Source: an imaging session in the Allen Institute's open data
# Motor cortex cells that switch when a water spout stops half a millimetre closer

A mouse was set the task of pulling a water spout towards itself with the activity of 100 neurons in its motor cortex. Those neurons were mostly occupied with something else. One set fired as she licked at the approaching spout and fell quiet once she was drinking, and a second set then took over. During the drink, about a quarter of the cells reported where the spout had happened to stop. The best of them told apart two positions half a millimetre from each other on 97% of rewards, though the next half millimetre was much harder to read.

This everyday activity also leaked into the machine. It gave some trials a head start, and twice it froze the task for about 100 seconds. The success rate rose from 43% to 74% during the session, but slow changes in the cells' resting brightness supplied about half of the extra drive, and the rise is weak evidence of learning.

## The circuit and the task

The cells lay 125 µm deep in primary motor cortex, at the top of layer 2/3, in a seven-month-old female mouse. Other work has shown that neurons in the tongue and jaw region of motor cortex encode the direction of licking and are needed for licks to the opposite side (Mayrhofer and colleagues, 2019; PMC6859494). The nominal position of this field is 0.6 to 1.1 mm medial to the centre of that region, and closer to the same study's whisker motor area.

The cells were picked by hand and imaged 30 times a second with a calcium indicator, which brightens when a neuron fires. The records do not give the cell types, the indicator or the mouse's earlier training. Activity is stated here as percent brightness above each cell's slowly tracked resting level. Ordinary background activity reads about 20 to 30% on this scale.

In each trial the spout withdrew and a tone sounded. Whenever a control signal computed from the cells exceeded a threshold, the spout advanced in steps of about 0.55 mm. If it covered 6 mm within ten seconds, a lick released water. The mouse earned 145 rewards in 270 trials over 55 minutes. In the usual version of this task one neuron controls the spout, a pole on the spout signals its distance through the whiskers, and mice improve within tens of trials (2026 preprint, PMC12991118). Here control was spread across the population, and the records mention no pole.

Each step shook the image at 11 Hz for a second or two, starting within about 30 ms, but added little noise to the control signal.

## 1. Two populations divide licking between them

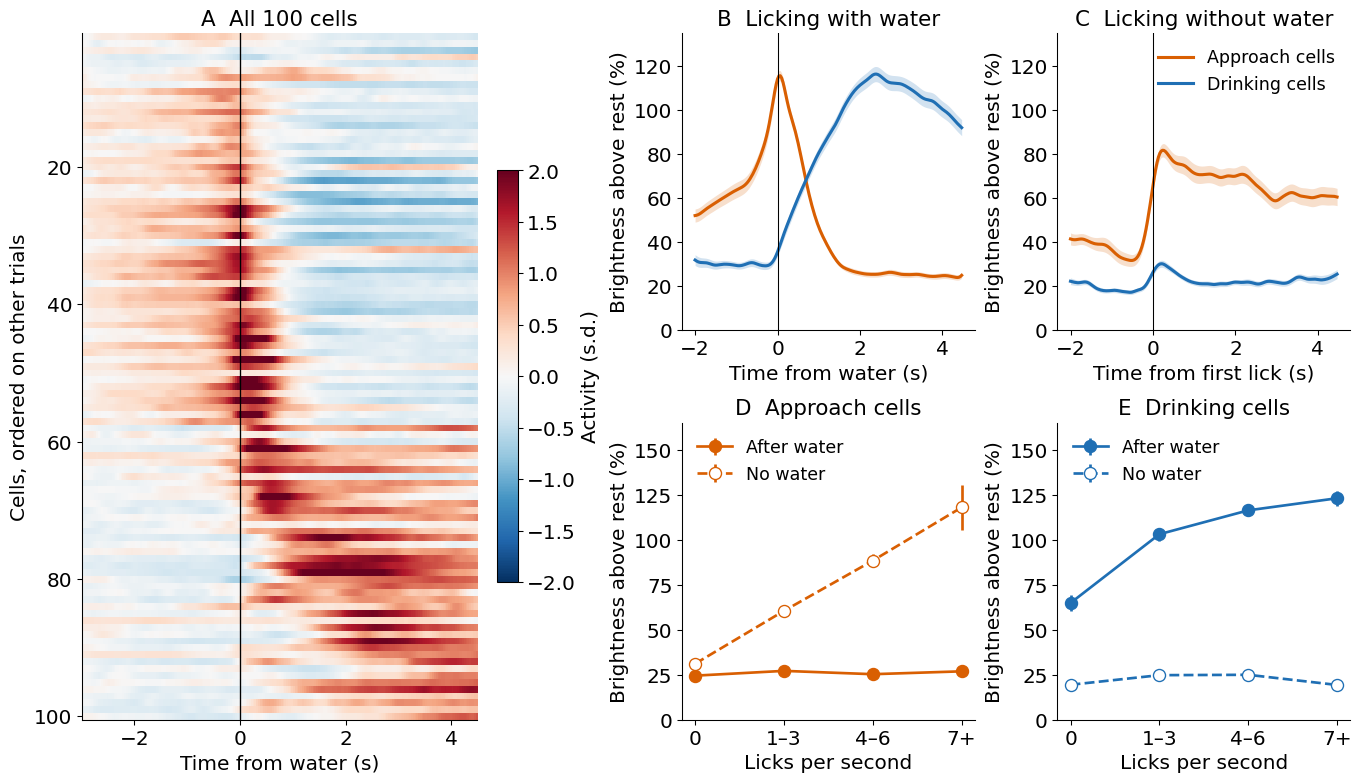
Of the 100 cells, 87 behaved differently at the moment of reward and during the drink that followed, judged against time-shifted recordings. Most fell into two groups. Fifty-four "approach cells" climbed as the spout arrived and peaked together, most within about 0.2 s of the water. Twenty-six "drinking cells" rose afterwards. The two group averages crossed 0.7 s after the water.

The drinking cells' peaks were spread from 0.6 to 4.5 s, in an order that repeated between alternate rewards (rank correlation 0.80). The pattern therefore keeps changing through a drink, though calcium lags firing.

Lick rate does not explain the handover. The mouse often licked the spout before it had come far enough to pay out. At four to six licks a second without water, approach cells stood at 88% and drinking cells at 25%. At the same lick rate after water, approach cells stood at 25% and drinking cells at 116%. Approach cells followed lick rate steeply before the water and ignored it afterwards. Five randomly chosen cells distinguished wet from dry licking in 89% of held-out half-second samples, and twenty reached 96%.

Both groups may care about a close spout as much as about water, since dry licks met a spout about 1.4 mm farther away. Occasionally the spout stayed at the mouth and the mouse licked it more than eight seconds after the reward. Drinking cells then reached 90%, against 113% during a real drink and 27% for dry licks at a more distant spout, while approach cells reached only 44%. Half of these late licks came from one episode, and some water may have remained.

The brain's estimated depth shifted by about 2 µm between approach and drinking. Removing everything that varied with brain motion halved the contrast but preserved its pattern across cells (correlation 0.91). So small a shift is unlikely to double or triple a cell's brightness, and posture probably changes along with the activity. Background glow from surrounding tissue cannot by itself produce two opposite patterns, although it may inflate the count of weak approach cells.

The likely explanation is that stretching for a target and lapping from it are different actions, with different sensory feedback, served by different cells. Local inhibition could sharpen the switch, but that is a guess.

## 2. During the drink, cells report where the spout stopped

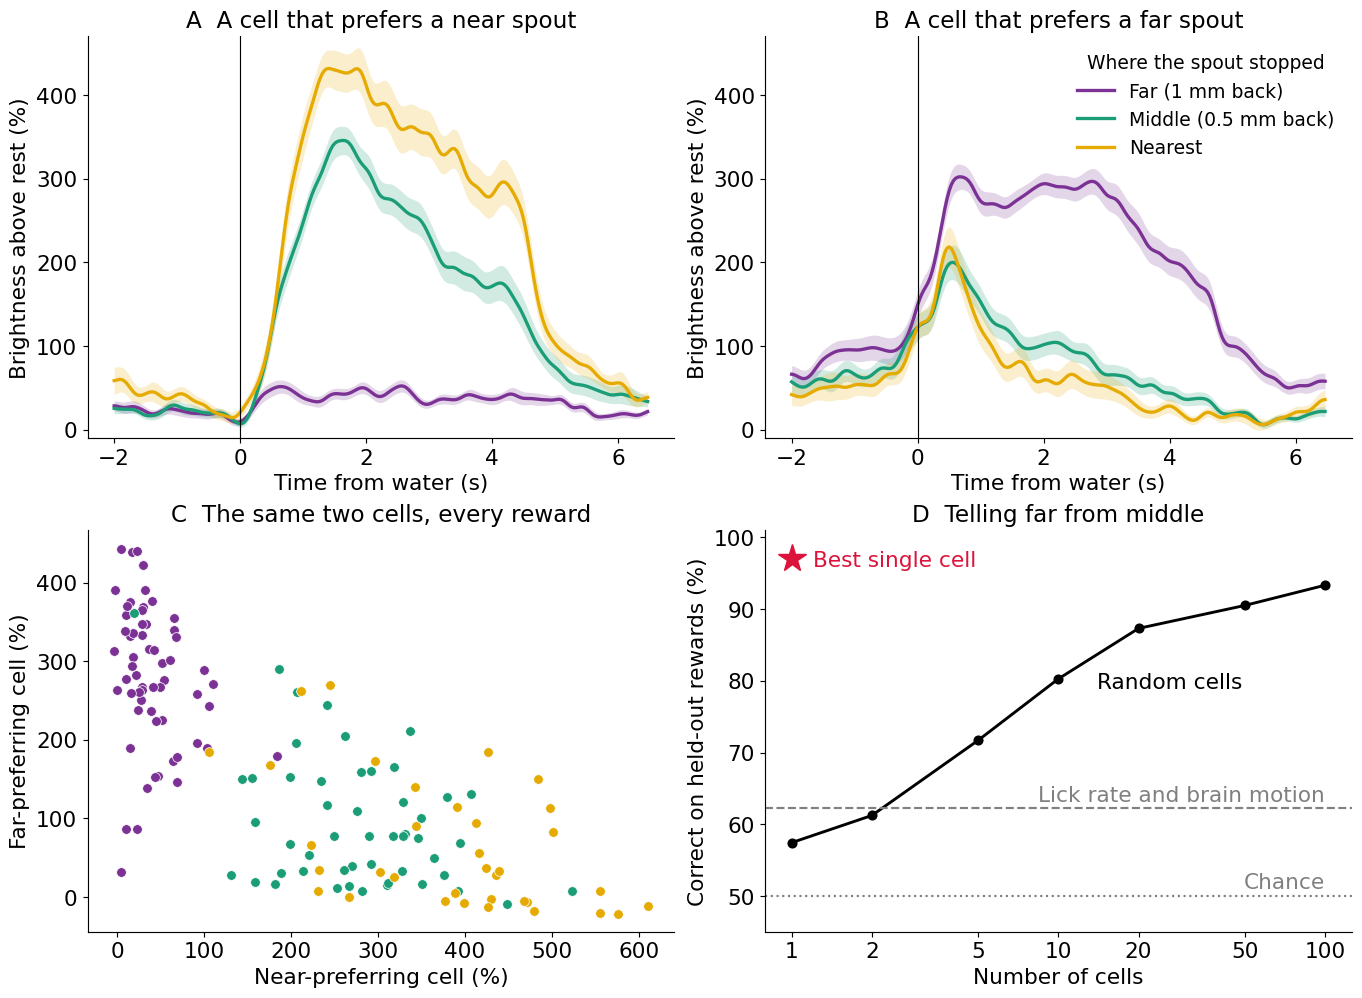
The apparatus ran an unplanned experiment. Eleven steps earned the water, but the spout sometimes took one or two more before the rewarded lick. Judging by the steps, it stopped in one of three places: far (1 mm short of its limit, 60 rewards), middle (about 0.5 mm short, 50 rewards) or nearest (35 rewards). The water valve opened for the same time in every case.

Some cells treated these as quite different events. Between 1 and 3.5 s after the water, one cell averaged 40% at the far position, 276% at the middle and 385% at the nearest. Another did the reverse, with 279%, 95% and 64%. For both, most of the change came across one half-millimetre step.

Close stops tended to follow quick trials, and the mouse licked slightly faster at them, 5.8 against 4.9 times a second. After allowing for lick rate, brain motion, trial length, arrival speed and time in the session, 27 cells still depended on position. Sixteen preferred a nearer spout and eleven a farther one. Preferences across the population were similar for the first and second halves of the rewards (correlation 0.88).

The best single cell, chosen on other rewards, told far from middle 97% of the time, and a typical cell 57%. Ten random cells reached 80%, twenty 87% and all 100 together 93%. Lick rate and brain motion together managed 62%. Neither the best cell nor the population told middle from nearest more than about 70% of the time. The cells therefore mark one boundary better than they measure distance.

Because the cells themselves moved the spout, they might have caused the position instead of reporting it. The control signal, which drove the extra steps, did predict the stop in the last second (74%). But the broader population pattern came later. It gave 53%, which is chance, in the seconds before the water, 66% in the first half second after it and 90% in the next.

The position signal thus develops over the first few licks. It probably reflects either an adjustment of tongue and jaw to the distance, or touch on the lips or whiskers from the spout or any pole. The sharp change between far and middle would suit a contact boundary. Without tracking of the face, command and sensation cannot be separated. Position explained about a quarter of the reward-to-reward variation in a typical position cell and three-quarters in the best.

## 3. The control signal avoids the circuit's two strongest patterns

The rule linking cells to spout was not saved, but it could be recovered from the machine's logged output. It behaved as a weighted sum of the cells, acting with a delay of about 0.35 s. Weights estimated from alternate trials agreed almost exactly (correlation 0.995) and stayed the same throughout the session. Fifty-nine cells pushed the spout forward and 41 held it back, some only slightly. No cell held more than about 3% of the total weight. Forward weights went mainly to quiet cells and backward weights to busy ones (rank correlation of weight with mean activity, −0.70).

The two strongest patterns of joint activity made up 35% of the population's variance and corresponded closely to the approach and drinking groups. They explained about 90% of the variation in each group's average, but under 5% of the variation in the control signal. Pushing and restraining cells rose together and largely cancelled. Weaker shared patterns did reach the signal. The top ten together explained 45 to 73% of its slower variation, depending on the stretch of the session, against about 50% for shuffled weights. Ten random cells captured only 14% of the signal's variance, and fifty captured 74%.

Much of the spout's progress depended on measurement noise. About half of the signal's variance during trials was flicker, independent from frame to frame and from cell to cell. In 77% of the frames that crossed threshold during trials, the surrounding half-second average was below it. Activity set the odds of a step, and noise usually picked the moment. The signal also crossed more often during an 81-second rest recording before the task (15% of frames) than during trials (8%).

Monkeys adapt within minutes to interfaces that use their existing activity patterns, but need days of staged training when new patterns are required (summarised by Feulner and Clopath, 2021; PMC7864452). This rule fits neither kind neatly. It did not follow the strongest patterns, yet existing ones could drive it.

## 4. Taking the spout away gives the next trial a head start

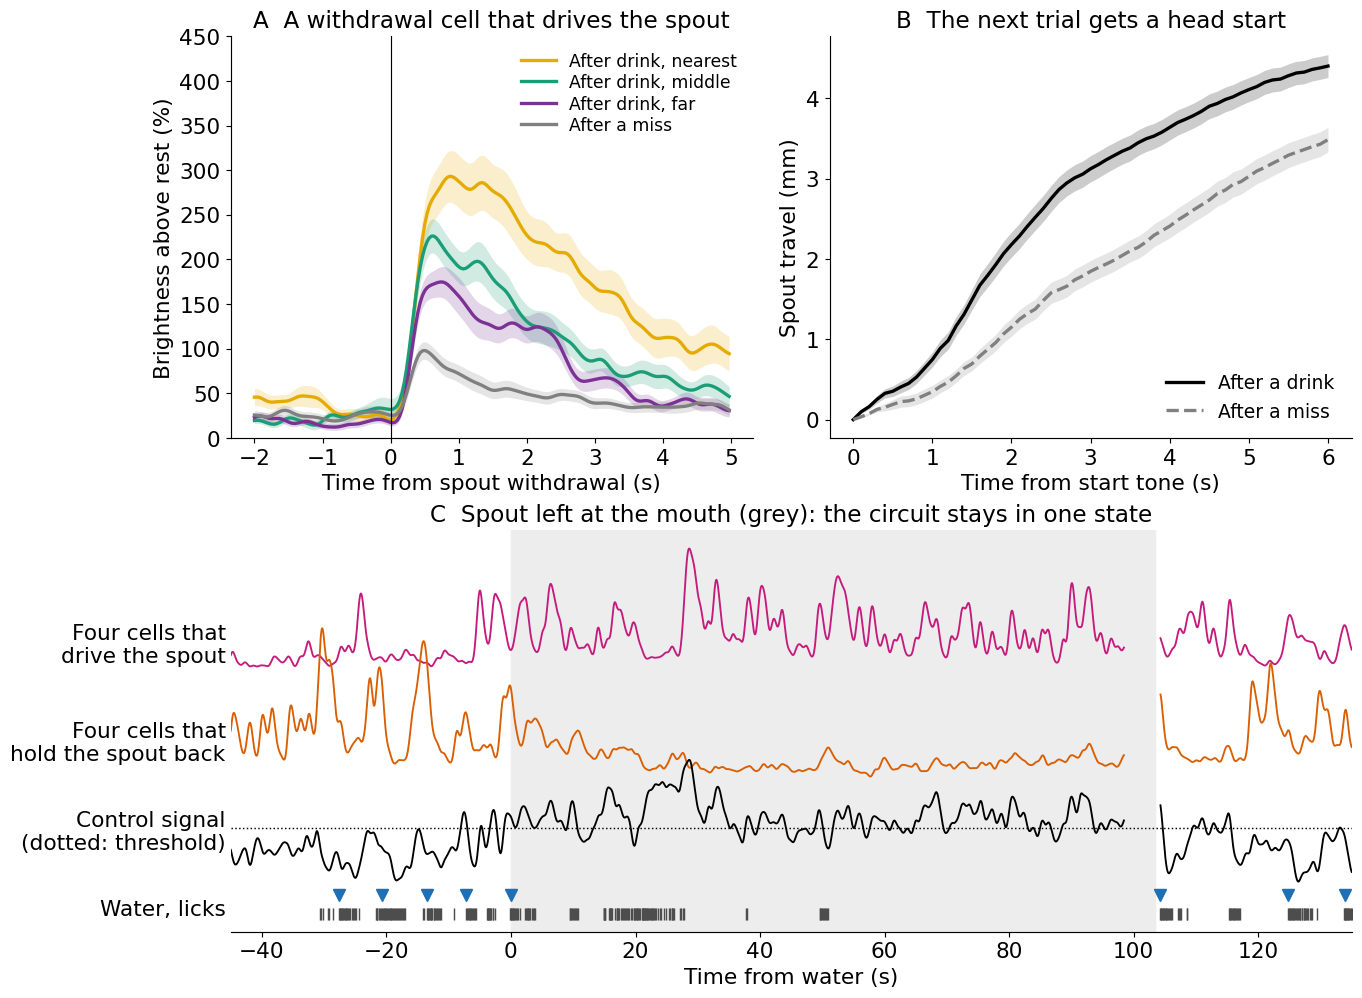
Five cells brightened clearly, by more than 30 percentage points, when the spout withdrew after a drink. The two strongest rose by 265 and 158 points, reaching half their peak in about 0.17 and 0.33 s. After a missed trial, when the spout left from farther away, they rose by only 112 and 57.

These cells were not timing the interval since the reward. Withdrawal normally came 4.5 s after the water. On 24 occasions when it came at least a second late, they did nothing at the usual time and responded fully when the spout moved. The tone followed withdrawal by only 0.18 s, so it may contribute, but it was the same after hits and misses.

The second of these cells happened to hold one of the two largest forward weights in the control rule. Its activity at the start of a trial grew with how close the spout had just been: 160% after a far drink, 206% after a middle one and 273% after the nearest. It took several seconds to subside. The response may signal lost contact or pursuit of the spout.

After a drink, the spout made 5.8 steps in the first three seconds of the next trial, against 3.4 after a miss. About two steps of that difference remained after allowing for slow trends in performance (p < 0.001). Trials finished within three seconds on 20% of occasions after a drink and 5% after a miss. The withdrawal cell was the largest contributor to the extra drive, and a forward-weighted drinking cell that stayed bright into the next trial added almost as much. The stronger withdrawal cell had a backward weight and opposed them. Eventual success was also higher, 62% against 44%, but slow trends could account for that.

One reward can thus speed the next without any synapse changing. A self-sustaining loop, in which each close drink sets up another, has little support. Three-second finishes were commoner after the nearest drinks (34% against 15%), but early steps hardly grew with closeness, and one stopping place did not reliably predict the next (rank correlation 0.16).

## 5. With the spout left at the mouth, the circuit can stay in one state for over a minute

After a reward, the next trial could begin only when the control signal had stayed below threshold for a second. At 45 and 52 minutes this failed to happen, and the spout remained at the mouth for 103 and 112 s. The cells ended neither stall. Imaging stopped 100 s into each trial, apparently at a preset limit, freezing the output above threshold until the trial was cut short, presumably by the experimenter.

In the later part of these stalls the mouse had almost stopped licking, yet the signal was above threshold on 57% of frames, seven times its rate during trials. The four largest forward contributors fired in repeated bursts and supplied 42% of the excess (panel C above). Four backward-weighted cells that were normally busy during trials went quiet and supplied another 45%.

Late image drift is not the whole explanation. The four bursting cells averaged 22% during trials and 72 to 324% in eight of the eleven other stalls longer than ten seconds, from the fifth minute onwards. In three late stalls they were much weaker.

High output here only delayed the next drink. A plausible mechanism is a loop through the apparatus. A parked spout maintains a touch or a posture, that maintains the activity, and the activity keeps the spout parked. Persistence generated within the cortex is possible, but nothing here requires it.

## 6. Success rose late, partly with resting brightness

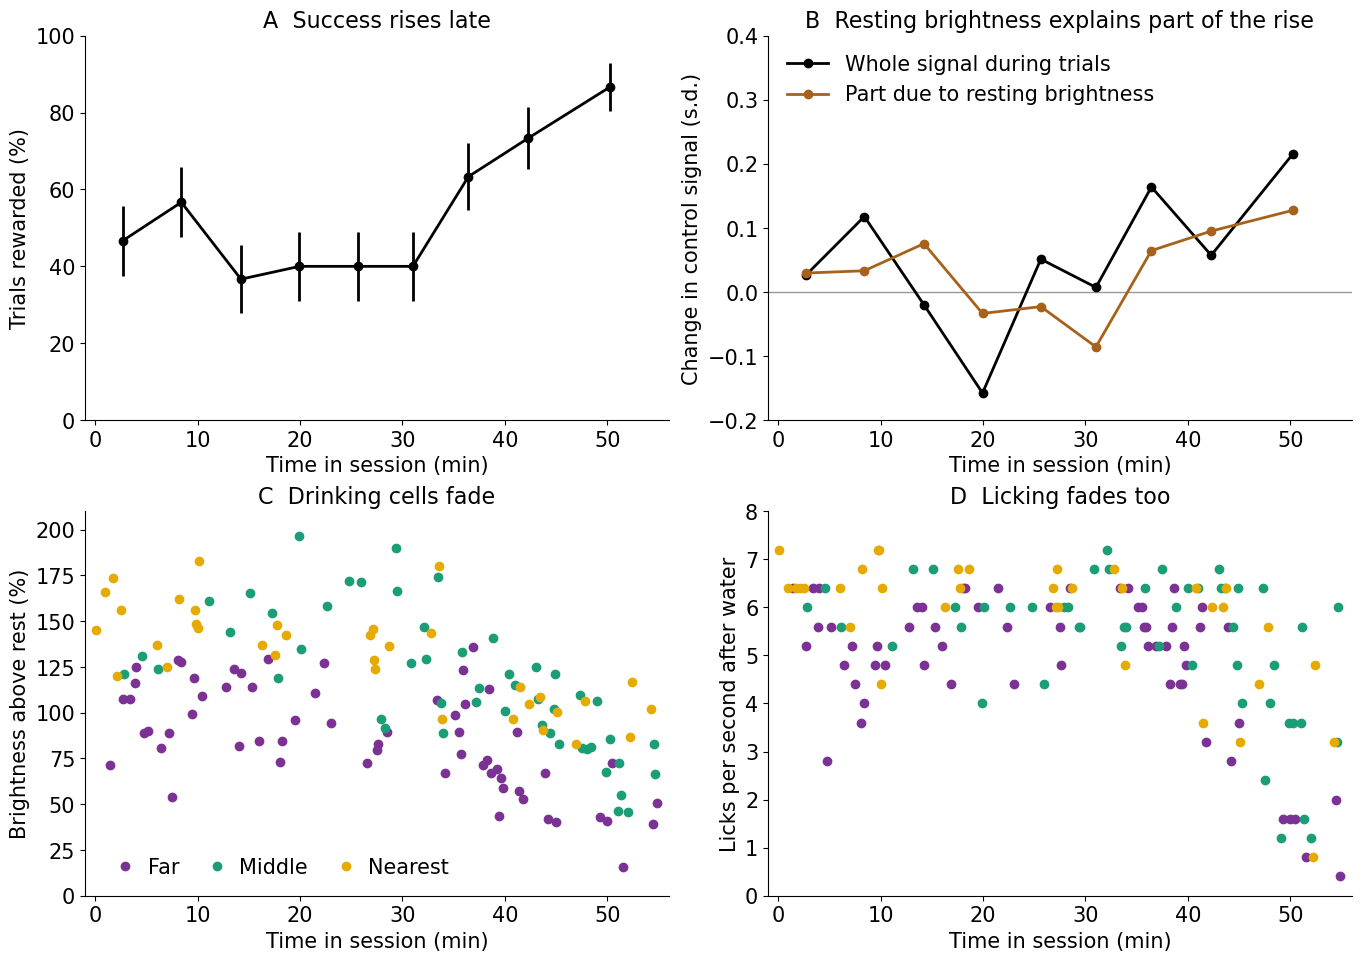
The mouse succeeded on 78 of the first 180 trials and 67 of the last 90, with the turn at about 34 minutes. The control signal during trials rose only slightly, by 0.13 of its standard deviation. Because the spout depended on rare threshold crossings, this small shift went with a large effect: the share of frames above threshold grew from 6.7% to 9.7%.

Slow changes in the cells' resting brightness, measured outside the stalls and passed through the fixed weights, added 0.07 to 0.09 standard deviations, half to two-thirds of the rise. With those changes removed, threshold crossings still grew to about 8.4%. Resting brightness had also given a similar lift near 14 minutes, when success was only 37%.

Other signs of learning were absent. Cells with forward weights did not increase their activity more than cells with backward weights (rank correlation between weight and change below 0.1). The helpful withdrawal cell did not strengthen, at 206% early and 199% late.

The field crept sideways throughout, jumped back at 12 and 29 minutes and ended about 5 µm out, which would alter each cell's measured brightness. That slide cannot be the only cause, because success had already reached 69% between 34 and 45 minutes, when average displacement was no greater than earlier. Resting brightness explained about four-fifths of the signal's rise in that period.

Slow optical or physiological drift probably made the task easier. But about half of the extra crossings remain unexplained, and a learned change in steady firing would also appear as resting brightness. Learning is neither shown nor excluded.

## 7. Drinking cells faded as success rose

Compared at matched spout positions, drinking cells averaged 128%, 124% and 83% in the three thirds of the session. Approach cells changed less, with 112%, 111% and 97%. Licking after the water held at 5.9 a second for two thirds of the session and then fell to 4.4, reaching about 3 in the last ten minutes. The tongue kept its rhythm, but bouts ended sooner.

The cells faded before the licking did. Between 40 and 45 minutes drinking cells were already 30% below their level in the first twelve minutes, while licking had fallen by only 5%. After allowing for lick rate, spout position and sideways drift, about two-thirds of the late fall remained. Eight of the 26 drinking cells declined reliably and none grew.

Waning thirst is a reasonable guess, acting through weaker drive to the cortex or a less vigorous style of drinking. However, ten of the 54 approach cells also declined, and that group dipped by about a fifth in the same five minutes. A general fall in arousal or in image quality could contribute.

## What this session adds

In this one mouse, superficial motor cortex distinguished licking at a distant spout from drinking at a close one, switched sharply across one half-millimetre step in its position and marked its departure. All of these are correlations in hand-picked cells, so the fractions need not hold for the area as a whole. They nonetheless show why an interface built on such cells is hard to interpret. The neurons that move the spout also respond to it, and a quick trial, a long pause or a rising success rate need not mean that the animal has gained control.

